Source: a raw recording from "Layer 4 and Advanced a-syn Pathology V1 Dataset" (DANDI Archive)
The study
Alpha-synuclein preformed fibrils, which seed Lewy-like aggregates, were injected into mouse primary visual cortex (V1), and neuronal calcium was imaged there in vivo, in layer 4 at 3-6 months after injection and, in a different mouse line, at an advanced stage of pathology.

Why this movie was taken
It is one of many runs collected to follow neuronal activity over months, and was not picked for what it shows. It is a spontaneous activity run in live Scnn1a-Cre:GCaMP8s mouse 1271, 6 months after injection; the file does not say whether this mouse got fibrils or was a control. GCaMP8s, targeted mainly to layer 4 excitatory neurons, brightens when they fire; it does not label aggregates. Left: two-photon fluorescence, fixed contrast. Right: rise above each pixel's 30th percentile in this clip (dF/F, black 0%, white +93%), same field; fine speckle is noise and embossed edges are tissue motion. Raw rate 10 frames per second; 4 raw frames averaged per movie frame (0.4 s), so faster events are blurred. The clip is 59.6 s (raw frames 609-1208 of 3000), rigidly aligned and smoothed; bleaching not corrected. Scale not recorded; orientation may be rotated or mirrored.

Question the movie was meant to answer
Which cells in this field change in calcium signal without a stated stimulus, when, how often, and are any changes shared between cells?

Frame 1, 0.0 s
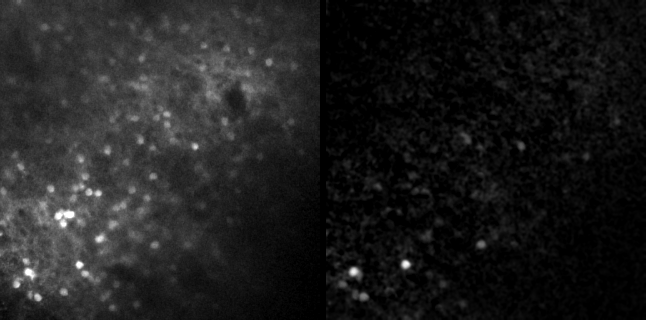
Layer 4 excitatory neurons of mouse visual cortex fill this field, seen as small round GCaMP8s-bearing somata in a haze of labelled dendrites and axons. In V1 these cells receive thalamic input, excite one another and pass activity to the upper layers, while inhibitory interneurons, not targeted here, restrain them. Spikes open voltage-gated calcium channels; calcium binds GCaMP8s and brightens the soma, then pumps and buffers clear it. The indicator rises fast, but 0.4 s averaging merges closely spaced spikes, so brightness reports recent firing rather than a spike count.

Without a stated stimulus, activity should reflect recurrent and thalamic drive and brain state. The run asks whether cells fire alone or together; seeded alpha-synuclein could alter that balance, but this mouse's treatment is unknown and aggregates are unlabelled.

At this moment activity is sparse. Two somata in the densely labelled group stand far above their own baselines, with a few weaker neighbours and one moderately active cell farther off, so their calcium was probably raised by firing just before or during this frame. The tight cluster of brightest somata is nearly dark in dF/F: its brightness reflects high expression or steady calcium, not a current transient. The dark gap among cells is probably a blood vessel.

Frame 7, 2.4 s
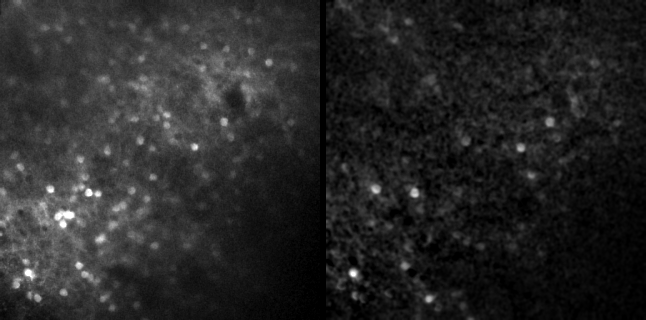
The layer 4 network shifts from a few cells active at separate times to several neurons rising close together. One of the two initially active somata sinks unevenly, from about 70% above baseline to 30% by 2.4 s, so its firing probably slackens rather than stops. The other stays bright almost throughout, probably kept high by repeated spiking. A neuron mid-field, weak at the start, climbs over about a second, peaks near 1.2-1.6 s and is now declining. A climb this slow for GCaMP8s suggests a run of spikes rather than one brief burst.

From about 2.0 s, two somata close to the tight bright cluster and one beside the probable vessel brighten within a frame or so of each other, and another low in the field follows by 2.4 s. The haze of neurites rises too, hinting at shared thalamic or recurrent input, perhaps with a change in arousal. Crescent-edged cells at 1.6 s show that the tissue moved just beforehand, but quiet somata stand out more, not less, as the haze rises. A focus shift is therefore an unlikely cause; a change in light level could still contribute.

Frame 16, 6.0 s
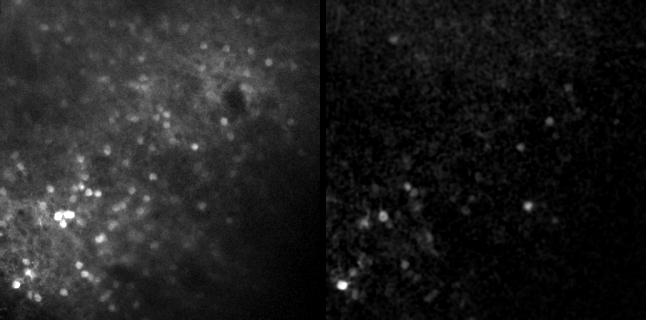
The group that rose together at 2.4 s disperses, and layer 4 activity passes to other neurons rather than building into a field-wide event. The soma that had fired persistently loses about half its signal by 3.2 s, and one of the two near the tight cluster loses most of its own. The second stays bright to about 4.0 s, then fades while the cell touching it climbs to its own peak at 5.2 s, so even adjacent neurons follow different time courses.

Two neurons, one near the probable vessel and the other mid-field, dim and then rise again together at 4.4-4.8 s, when a third cell at the vessel edge lights up. Their repeated pairing suggests shared input, though two coincidences are weak evidence. By 6.0 s they decline, while one soma low in the dense group and one isolated neuron surge within about 0.4 s, consistent with fresh bursts.

A member of the tight cluster now brightens as well, so those cells are not simply silent high expressers. The neuropil glow at 5.6 s vanishes by 6.0 s with the tissue nearly still, so shared neuropil calcium or light level explains it better than motion.

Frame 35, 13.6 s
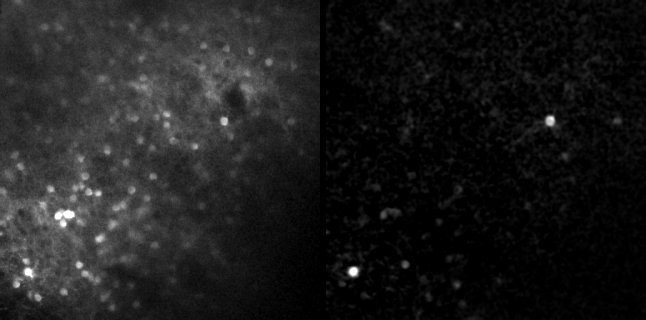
Layer 4 activity hands over between neighbouring neurons, then narrows to two strongly active cells. The soma low in the dense group stays bright until about 9.6 s, with a second peak near 9.2 s, and falls to about a third above baseline by 10.8 s, so its firing probably continues in bursts before tapering. A neighbour a few cell widths away, weakly raised at 8.4 s, becomes strongly active by 10.4 s and stays so, probably through sustained spiking. Thin processes radiate from it like a star as it lights up, probably its own dendrites filling with calcium. Another soma nearby climbs with it, peaks near 12.0 s and fades by 13.6 s, so their overlap is only partial. The active tight-cluster member and the isolated neuron also wane.

At 13.6 s the neuron beside the probable vessel flares without its mid-field partner, weakening the earlier case for their shared input.

Several other cells in the dense group, raised at 11.2-12.4 s, drop with the haze by 13.6 s. The tissue jumps slightly at 13.2 s, but quiet somata do not regain contrast as the haze falls, so a return to focus does not explain the drop and a real local lull is more likely.

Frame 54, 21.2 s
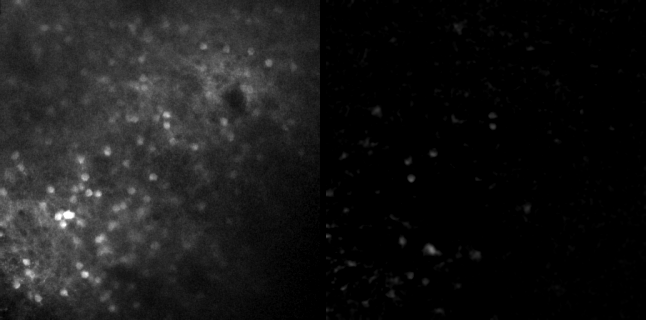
Layer 4 produces a shared onset at 16.0 s, followed by a staggered bout and a lull. The neuron beside the probable vessel dips to about 40% at 14.8-15.2 s, jumps at 16.0 s, holds 80-90% until 17.6 s and fades by about 19 s, consistent with sustained firing that then tapers. A different mid-field neuron, not its earlier partner, is active at 14.4-14.8 s and raised again from 17.2 to 20.8 s; the earlier partner stays silent, so that pairing has broken down.

At 16.0 s three separate cells go from near baseline to about 40% within one frame: a distant isolated neuron, a mid-field soma and one of the adjacent somata beside the tight cluster. The mid-field one fades by 17.6 s while the cluster-side one strengthens to about 80%, and another low in the dense group lights up by 16.8 s. The previously sustained low soma wanes. The common start with different courses suggests common excitatory drive or arousal, filtered by each cell's own inputs.

The neurite haze rises with this group and vanishes by 18.8 s. The tissue is still at 16.0 s and quiet somata keep their contrast, so shared synaptic activity or light level fits better than a focus shift. By 21.2 s only weak signals remain, some crescent-edged from motion, so not all are firing.

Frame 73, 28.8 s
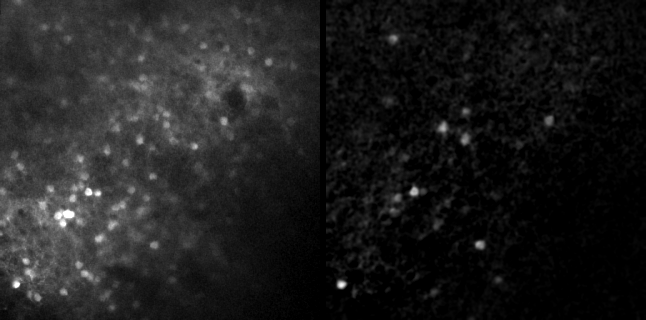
Layer 4 leaves its lull with a second staggered bout of sparse firing. A mid-field neuron and one of two adjacent somata beside the tight cluster light up at 22.0 s, and two neurons low in the field join by 22.4 s. The first two are already fading at 23.6 s, when one of the low pair peaks at about 85%, and all are weak by 24.8 s. That low neuron is the outlying cell that was moderately active at the start. The timing suggests brief shared excitation that each cell answers with its own spike train.

The soma low in the dense group that surged at 6.0 s then fires again and dominates: it lights up at 26.0 s, stays near 90% through 27.6 s and is lower by 28.8 s, probably from sustained firing. A soma near the tight cluster flares at 26.4 s but has mostly faded by 27.6 s.

At 28.8 s the mid-field neuron and the low one that peaked late rise again, with new partners. Of the adjacent somata, the other one now leads, so contact does not dictate joint firing. The diffuse glow near the probable vessel at 27.6 s appears with the tissue still, so it is more likely neuropil activity than a focus shift.

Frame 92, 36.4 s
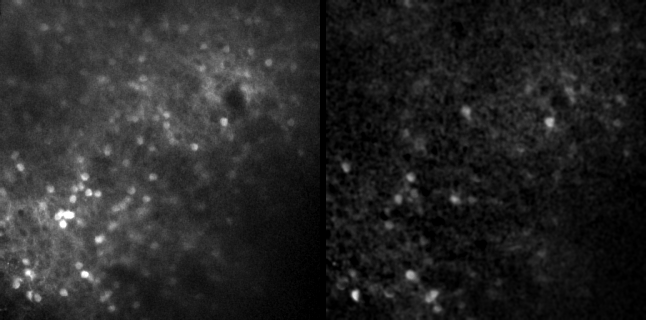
Layer 4 passes from one small active set to another over several seconds, with long overlaps rather than a shared start and stop. The leading adjacent soma beside the tight cluster stays raised from 28.8 to about 34.0 s and is nearly back to baseline by 36.4 s, so repeated spiking probably held its calcium up.

Two mid-field neurons that begin raised together separate: one peaks near 29.2 s and wanes, while the other peaks near 31.6 s and fades after 34.0 s. A third, nearer the tight cluster, switches on at 31.6 s and is still active at 36.4 s. The low neuron active at 28.8 s also fades, while several somata in the dense group rise by 31.2 s, consistent with local drive moving on to different cells.

The vessel-side neuron flares again from 35.6 s, alongside several other cells and, by 36.4 s, a faint rise in haze. Somata and haze dim across the field at 30.0 and 35.2 s. At 30.0 s the tissue is still and everything, quiet somata included, falls by about 7%, so a small light-level or absorption change fits best. At 35.2 s the tissue is also jittering sideways, so the joint rebound is weak evidence of synchrony.

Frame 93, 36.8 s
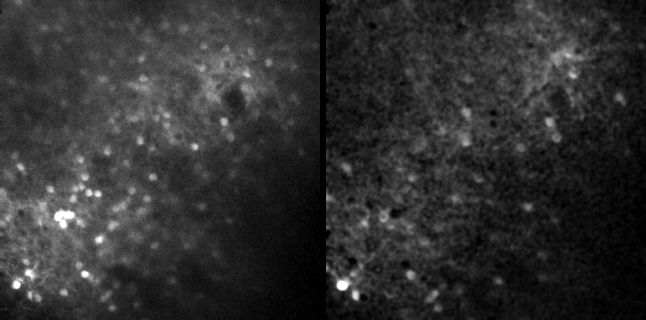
One layer 4 neuron low in the dense group fires strongly as haze brightens across the whole field. It is the soma that was strongly active at 6 and 26 s, so it is a repeat burster. Its soma goes from a faint ring to the brightest dF/F signal present within 0.4 s, and it also brightens clearly in raw fluorescence. That fits calcium entry during a fresh burst of spikes. Thin processes lit beside it are probably its dendrites or those of close neighbours.

Meanwhile the vessel-side neuron and several somata near the tight cluster dim as the haze rises, by about 13-16% over most of the field and 23% around the vessel relative to their usual level. The tissue barely moves and quiet somata gain contrast with the haze, so an out-of-plane shift, which would blur them, is an unlikely cause of the glow. The field-wide part could be neuropil calcium or a change in light level; in V1 layer 2/3, neuropil signals are coherent over wide areas (PMC5519560). The extra rise around the vessel is local and more likely neuropil activity. The dark patches beside ring-shaped somata mark cells that stayed flat or shifted slightly, so their joint dimming is not good evidence of shared silencing.

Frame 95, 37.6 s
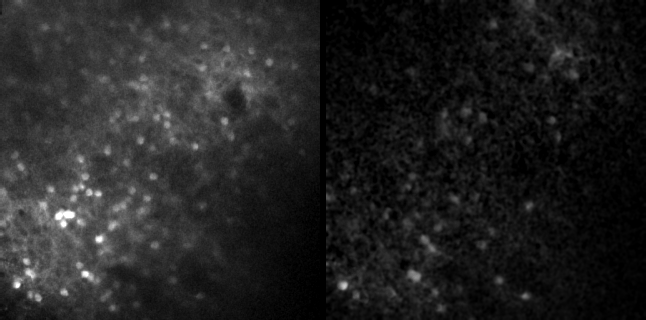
The layer 4 network settles into low activity as the field-wide haze of 36.8 s drains away. The haze is still high at 37.2 s and near its usual level by 37.6 s, and the quiet somata lose a little contrast with it rather than sharpening. The change is therefore a fall in diffuse signal or light level rather than tissue returning to its plane. Several somata read as dark holes at 37.2 s because they stayed at or below baseline while their surroundings were raised, and they disappear as the surroundings fall. One such soma low in the dense group is silent throughout, while the cell touching it stays raised from 36.4 to 37.6 s, another case of neighbours behaving separately.

The strongly active low neuron stays bright at 37.2 s and remains clearly raised, though weaker, at 37.6 s, as expected if its firing tapers and calcium is being cleared. An isolated neuron low in the field brightens gradually and may be firing anew. Weak mid-field signals and a fading glow near the vessel could be residual calcium in somata and neurites.

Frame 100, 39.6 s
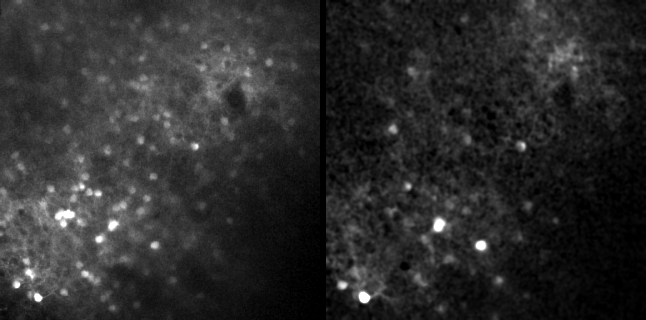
Layer 4 breaks its lull with the strongest shared onset so far. Two separate neurons, one near the tight cluster and one just outside the dense group, go from near baseline to 70-80% within one frame at 38.0 s, in raw fluorescence as well, and a distant neuron joins at 38.0-38.4 s. The outer cell of the pair has fired before, at the start and at 22-31 s. Their somata stay bright to 39.6 s, so spiking probably continues. Both dip slightly at 39.2 s, but the tissue jumps sideways then, so that dip is weak evidence of coupling. One shared onset suggests common input without proving a connection.

At the far edge of the dense group, one soma climbs steadily from 38.4 s, while the strong low neuron of 36.8 s surges again near 38.4-39.2 s, then fades. Local neurites brighten around them from 38.0 s while distant haze stays low, favouring local activity.

Recruitment then spreads briefly: a soma above the tight cluster peaks at 39.2 s and a mid-field neuron flares at 39.6 s. Embossed edges at 38.8 s reflect sideways jitter, but quiet somata stay sharp as the wider haze grows, so it is not simply defocus. The isolated low neuron fades, so its suspected new firing was not sustained.

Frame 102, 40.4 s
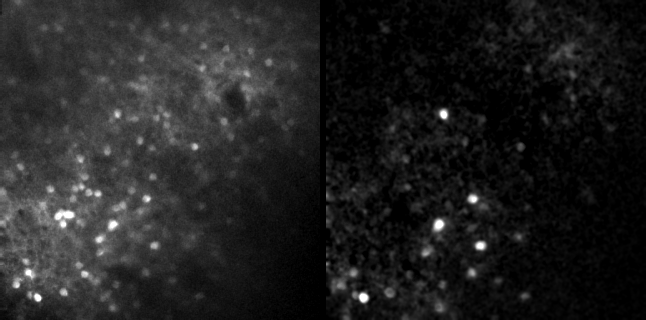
Layer 4 recruits more neurons while the pair that began firing together at 38.0 s stays strongly active, so the bout spreads in steps rather than as one synchronous burst. A mid-field soma, indistinct at 39.6 s, lights up by 40.0 s and is brighter still at 40.4 s. A second, between it and the sustained pair, goes from faint to strongly active in the last 0.4 s. Both also stand out in raw fluorescence and far exceed their neighbours, which fits fresh spike bursts. A neuron low in the field, far from the second, switches on in the same frame, and a close neighbour of the sustained inner cell begins to rise too, so this last step is shared. The bright neuron at the far edge of the dense group also stays active, while its fainter neighbour fades.

The mid-field neuron that flared at 39.6 s loses much of its signal by 40.0 s, suggesting a brief burst. The field-wide haze falls by 40.4 s with the tissue almost still and no gain in sharpness, so it was probably diffuse activity or light level, not motion, and the new low somata are firing rather than returning to focus.

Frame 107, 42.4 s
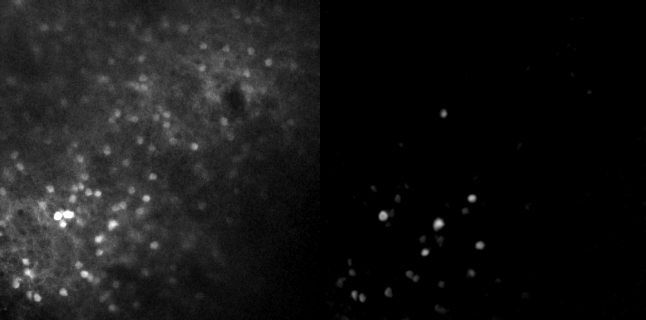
Layer 4 recruits the rest of this bout and then hands on to new neurons as it wanes. The far-edge neuron low in the dense group falls steadily from 40.4 s and has lost most of its signal by 42.0 s. The pair that started together at 38.0 s now separates: the outer cell falls steadily, while the one near the tight cluster weakens to about 41.6 s and partly recovers at 42.0 s, probably through renewed spiking. Their shared onset therefore did not bind their later firing.

A close neighbour of that recovering cell climbs from 40.4 s, peaks near 41.2-41.6 s and fades, and two neurons low in the field peak with it at 41.2 s. A tight-cluster member rises sharply between 41.6 and 42.0 s. The two cells recruited near 40 s stay bright until 41.6 s, consistent with sustained firing.

At 42.4 s all somata dim and the haze and even background speckle vanish across the field. Raw cells remain sharp: quiet somata lose only about 3% of their contrast while the haze loses 10%. A light-level change alone would dim both equally, so part of this is probably a fall in diffuse neuropil signal; it is still weak evidence of synchronous silencing of somata.

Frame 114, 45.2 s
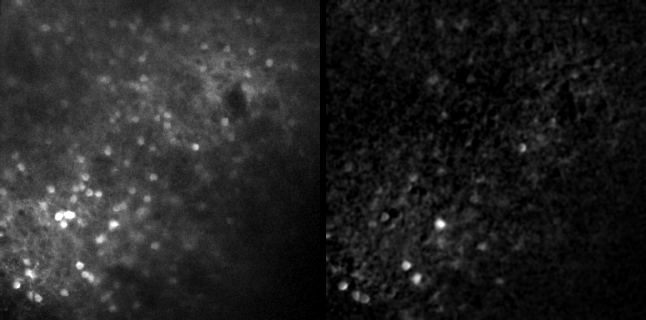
Layer 4 finishes one bout and starts another among different neurons. The mid-field cell and the inner cell recruited near 40 s fade by about 44.0 s, and the outer cell of the former pair declines more slowly. These signals fall even as background speckle returns, so calcium is probably clearing as firing tapers. One neuron near the tight cluster stays strongly active throughout, which suggests continued spiking.

By 44.0 s a soma low in the dense group has flared, and it slowly weakens through 45.2 s. Its touching neighbour, faint at 44.0 s, climbs until the two are similarly bright. This staggered pairing could reflect shared local input or one exciting the other, but 0.4 s sampling cannot separate these.

A mid-field neuron also rises modestly from 44.4 s. The tight-cluster member fades, partly rebounds, then dims beside a dark patch at 45.2 s, where motion confounds it. The haze and speckle return by 43.6 s more strongly than the quiet somata brighten, so recovering neuropil calcium is probably part of it, though the tissue also jumps at that moment.

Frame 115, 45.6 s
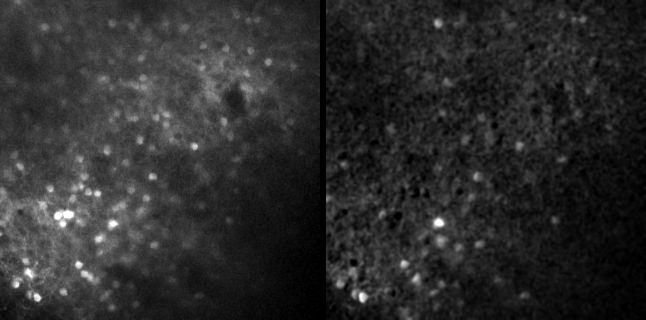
Tissue movement and a field-wide brightening now overlie layer 4 activity, although several neurons are clearly active. The tissue slides sideways by its largest step of the clip between 45.2 and 45.6 s, which can turn several somata near the tight cluster into dark holes. The haze rises by about 13% from 44.8 s, but quiet somata brighten with it in proportion, so it is not blur from lost focus. A light-level change fits that scaling; joint recruitment of neurites is possible but cannot be told apart from it.

The neuron near the tight cluster remains strongly raised through this shift, so its spiking probably continues. In a touching pair low in the dense group, one soma brightens markedly while the other does so less and only briefly, which fits a new burst mainly in one cell. It is the far-edge neuron of the 38-42 s bout, firing again. Two other close somata nearby fade together, perhaps as firing tapers, though motion could also lower both.

A distant isolated neuron lights up as a compact soma, a plausible fresh burst. A mid-field cell's faint crescent fills into a brighter soma; realignment may contribute, so its apparent joint onset with the distant cell is weak evidence of coupling.

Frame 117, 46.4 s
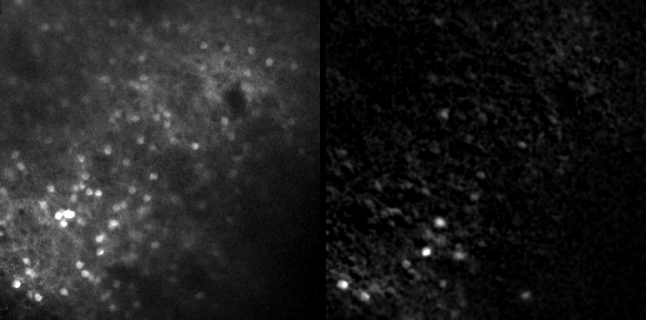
A layer 4 neuron in the dense group, close to the persistently active cell near the tight cluster, fires again: it is the same close neighbour that burst at 41.2 s. Its soma is indistinct at 45.6 s, strongly raised by 46.0 s and among the brightest dF/F signals by 46.4 s. It also stands out in raw fluorescence and stays bright while the haze collapses, so calcium entry explains it better than motion. The persistently active cell fades as this one rises, probably because its firing tapers. The two overlapped in the earlier bout, so this handover does not show that one drives or inhibits the other.

Lower in the group, the soma that brightened markedly at 45.6 s peaks at 46.0 s and then weakens, while the repeat-bursting low neuron of 26 and 37 s strengthens once more. An isolated low neuron remains modestly raised through 46.4 s, and a cell beside the new burst climbs last.

The distant neuron and its apparent mid-field partner lose most of their signal with the haze, so their suspected joint burst was brief. Embossed edges at 46.4 s show that the tissue has not fully realigned.

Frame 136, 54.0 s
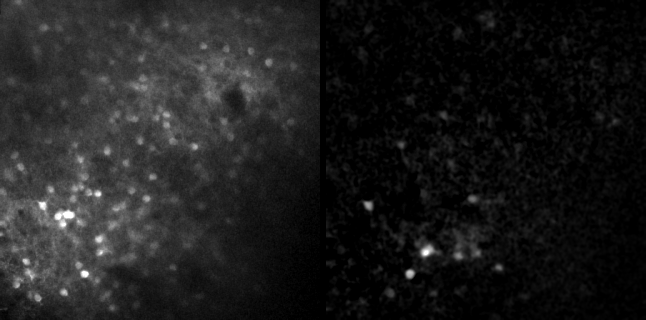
A layer 4 neuron in the dense group turns its renewed burst into one of the longest-held signals of the clip. It stays mostly 70-80% above baseline from 46.4 to 54.0 s, with dips to 55-60%, far longer than GCaMP8s clearance would take, so repeated spiking probably sustains its calcium. Thin processes beside it, probably dendrites of this or adjacent cells, also light up from about 50.4 s.

Around it, the active set turns over. The formerly persistent neuron near the tight cluster is gone by 48.8 s, and the bright low pair fades by 50.4 s. A nearby neuron that started within 0.4 s of the dominant one peaks near 49.2 s and wanes after 51.6 s amid a local glow that may be neuropil; this long overlap suggests a shared local drive. Of two touching somata, the upper fades as the lower climbs slowly to a bright signal at 54.0 s, also visible in raw fluorescence. A neuron beside the tight cluster builds from 48.8 s. The other courses are gradual and staggered, closer to independent spike trains than to a shared burst.

The wide haze at 47.6 s is brief. Haze and speckle drop together at 49.6 and 52.0 s, when quiet somata dim only about 4-5% against 10-12% for the haze, so diffuse neuropil signal probably dipped; neither shows synchrony of somata.

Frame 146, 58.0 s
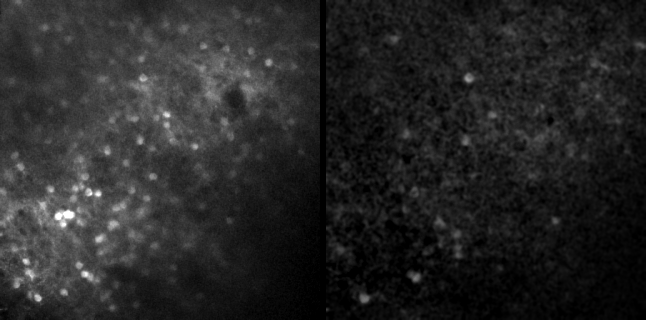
Layer 4 ends its longest-held signals and recruits a brief, staggered mid-field group. The dense-group neuron that had stayed high drops by 54.8 s, partly recovers by 56.0 s and is nearly gone at 57.2 s. A nearby neuron that shared its long run rises and falls with it, while the brighter of the low touching pair holds to 56.0 s and then falls. Their signals stay low after background speckle returns at 57.2 s, so firing probably tapered. The neuron beside the tight cluster fades earlier, by about a third at 54.4 s and almost entirely by 56.4 s.

One faint mid-field soma is joined by two others at 54.8 s, and two adjacent cells flare at 55.2 s before the haze rises. This favours a short shared excitation. Further cells at 56.0 s come with haze and dark holes, but the tissue barely moves, so most of them probably fired too.

An isolated neuron, active from 56.0 s, stands out even through the field-wide dimming at 56.8 s, consistent with real firing. A low neuron rises from 57.2 s. At 58.0 s a ring-shaped upper soma brightens amid renewed haze, well above its own surroundings: a probable burst.

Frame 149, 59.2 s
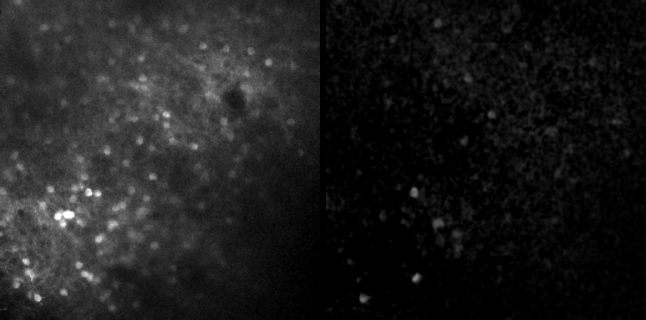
A layer 4 neuron beside the tight cluster, probably one of the two adjacent somata followed earlier, fires a fresh burst as the upper ring-shaped cell finishes its own. The first goes from a faint ring to strongly raised between 58.0 and 58.4 s, peaks near 58.8 s and dims by 59.2 s, while its close neighbour shows no matching rise. The upper soma fades sharply by 58.8 s, also in raw fluorescence, while the haze persists, which supports a real, brief burst followed by calcium clearance. The isolated neuron declines too, while two low neurons stay raised, probably through continued spiking.

A soma far above brightens briefly at 58.8 s, standing well clear of the haze around it with the tissue still, so it probably fired; it is the distant cell that lit up at 45.6 s. Haze and speckle then collapse widely, making the joint dimming at 59.2 s weak evidence of silencing.

Across the clip, firing is sparse, staggered and passed among changing cells. Onsets nevertheless bunch in time more than independent cells would give, even away from moments of motion or changing haze, so some loosely shared drive is likely.

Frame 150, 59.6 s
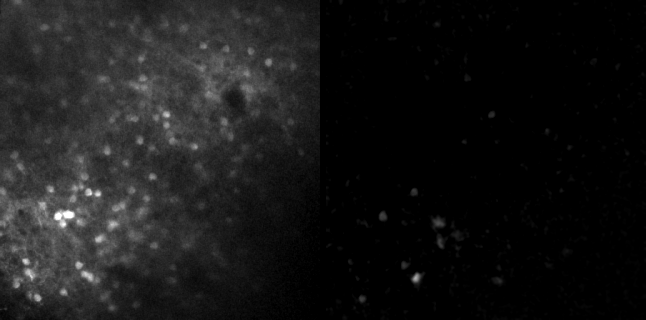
A layer 4 neuron low in the dense group strengthens slightly while nearly everything else dims, so it probably keeps spiking as the clip ends. Its soma is the brightest dF/F signal at 59.6 s. The other low neuron, raised alongside it at 59.2 s, loses most of its signal, so the two now part ways. A tight-cluster member goes from barely detectable to weakly raised, and a small soma near the leading low neuron also reappears. Both rise by only about a tenth of baseline, no more than they flickered a second before, so fresh calcium entry is possible but not established.

The neuron beside the tight cluster keeps fading after its burst, but its decay cannot be timed here: haze and background speckle vanish across the field while raw somata stay sharp, as at 42.4 s. The haze loses about 8% and quiet somata about 4%, so fading neuropil signal and a light-level change may both contribute, and the mid-field dimming is not good evidence of shared silencing.

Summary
Layer 4 excitatory neurons combine thalamic, recurrent and inhibitory input. When they spike, calcium enters and GCaMP8s brightens; when firing stops, pumps and buffers clear the calcium. Over this minute, activity stayed sparse: typically four or five somata, and at most about a dozen, stood more than 30% above baseline at any time. Small groups rose loosely together near 2.0–2.4, 16.0 and 22.0–22.4 s, then dispersed as other cells took over. The strongest shared onset came at 38.0 s, when two separate neurons jumped to 70–80%; others joined by 40.4 s, and the pair later diverged. A neuron that had burst at 41.2 s fired again at 46.0 s and stayed high to 54.0 s, probably through sustained spiking. Staggered mid-field bursts followed at 54.8–56.0 s, and one low neuron led at the end. Diffuse fluorescence also rose and fell by 10–15% across the whole field (high at 36.8, 39.6 and 45.6 s; low at 26.8, 42.4, 49.6, 52.0 and 59.6 s). Quiet somata kept their contrast, so focus shifts do not explain this; neuropil calcium and light level remain candidates. Sideways jitter, largest at 45.6 s, added embossed edges.

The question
The movie answers this partly. It clearly shows that individual neurons, many in or near the dense group, change calcium without a stated stimulus, for under a second to about ten seconds. Several recur: one low dense-group neuron had four bouts, starting at about 5.6, 26.0, 36.8 and 44.0 s; the vessel-side neuron rose roughly five times between 2 and 37 s; the outer cell of the 38.0 s pair was active at 0.0, 22.4–24.8, 26.4–32.0 and from 38.0 s. Sharing is limited but real: onsets bunch in time more than independent cells would give, even away from motion or haze changes. The best cases are 16.0 and 38.0 s and the cells joining at 40.4 s; most other groups are staggered. Diffuse rises and falls cannot be read as soma synchrony, and similar ones occur in other runs, including another mouse. Treatment effects cannot be judged.

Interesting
1. Two neurons stayed at least 50% above baseline for about 8 s each (38.0–46.4 and 46.0–54.4 s), far beyond expected GCaMP8s clearance. They could be sustained spike trains, or impaired calcium removal. I am confident of the duration, not the cause; in layer 2/3 of seeded mice, transient kinetics were unaltered (PMC8643497), which favours spiking. Cell-attached recording during imaging would separate them; comparing plateau durations in fibril and control mice would test a link to pathology.

2. The same somata return many seconds apart, so a small subset may carry much of the activity, through stronger input or higher excitability. Confidence is moderate, since high expression makes cells easier to detect. Seeded mice showed raised spontaneous activity and synchrony in layer 2/3 of somatosensory cortex (PMC8643497). Event rates over all runs, controlled for baseline brightness, would test whether layer 4 does the same.

3. The tight cluster stays very bright in raw fluorescence, yet is not inert: one member rose by up to about 65% for some 7 s from 6.0 s and again near 42.0 s. Its brightness may reflect strong expression, raised resting calcium or unhealthy cells; I cannot tell which. Checking for nuclear indicator filling, imaging a co-expressed calcium-insensitive marker and later staining for phosphorylated alpha-synuclein would help.

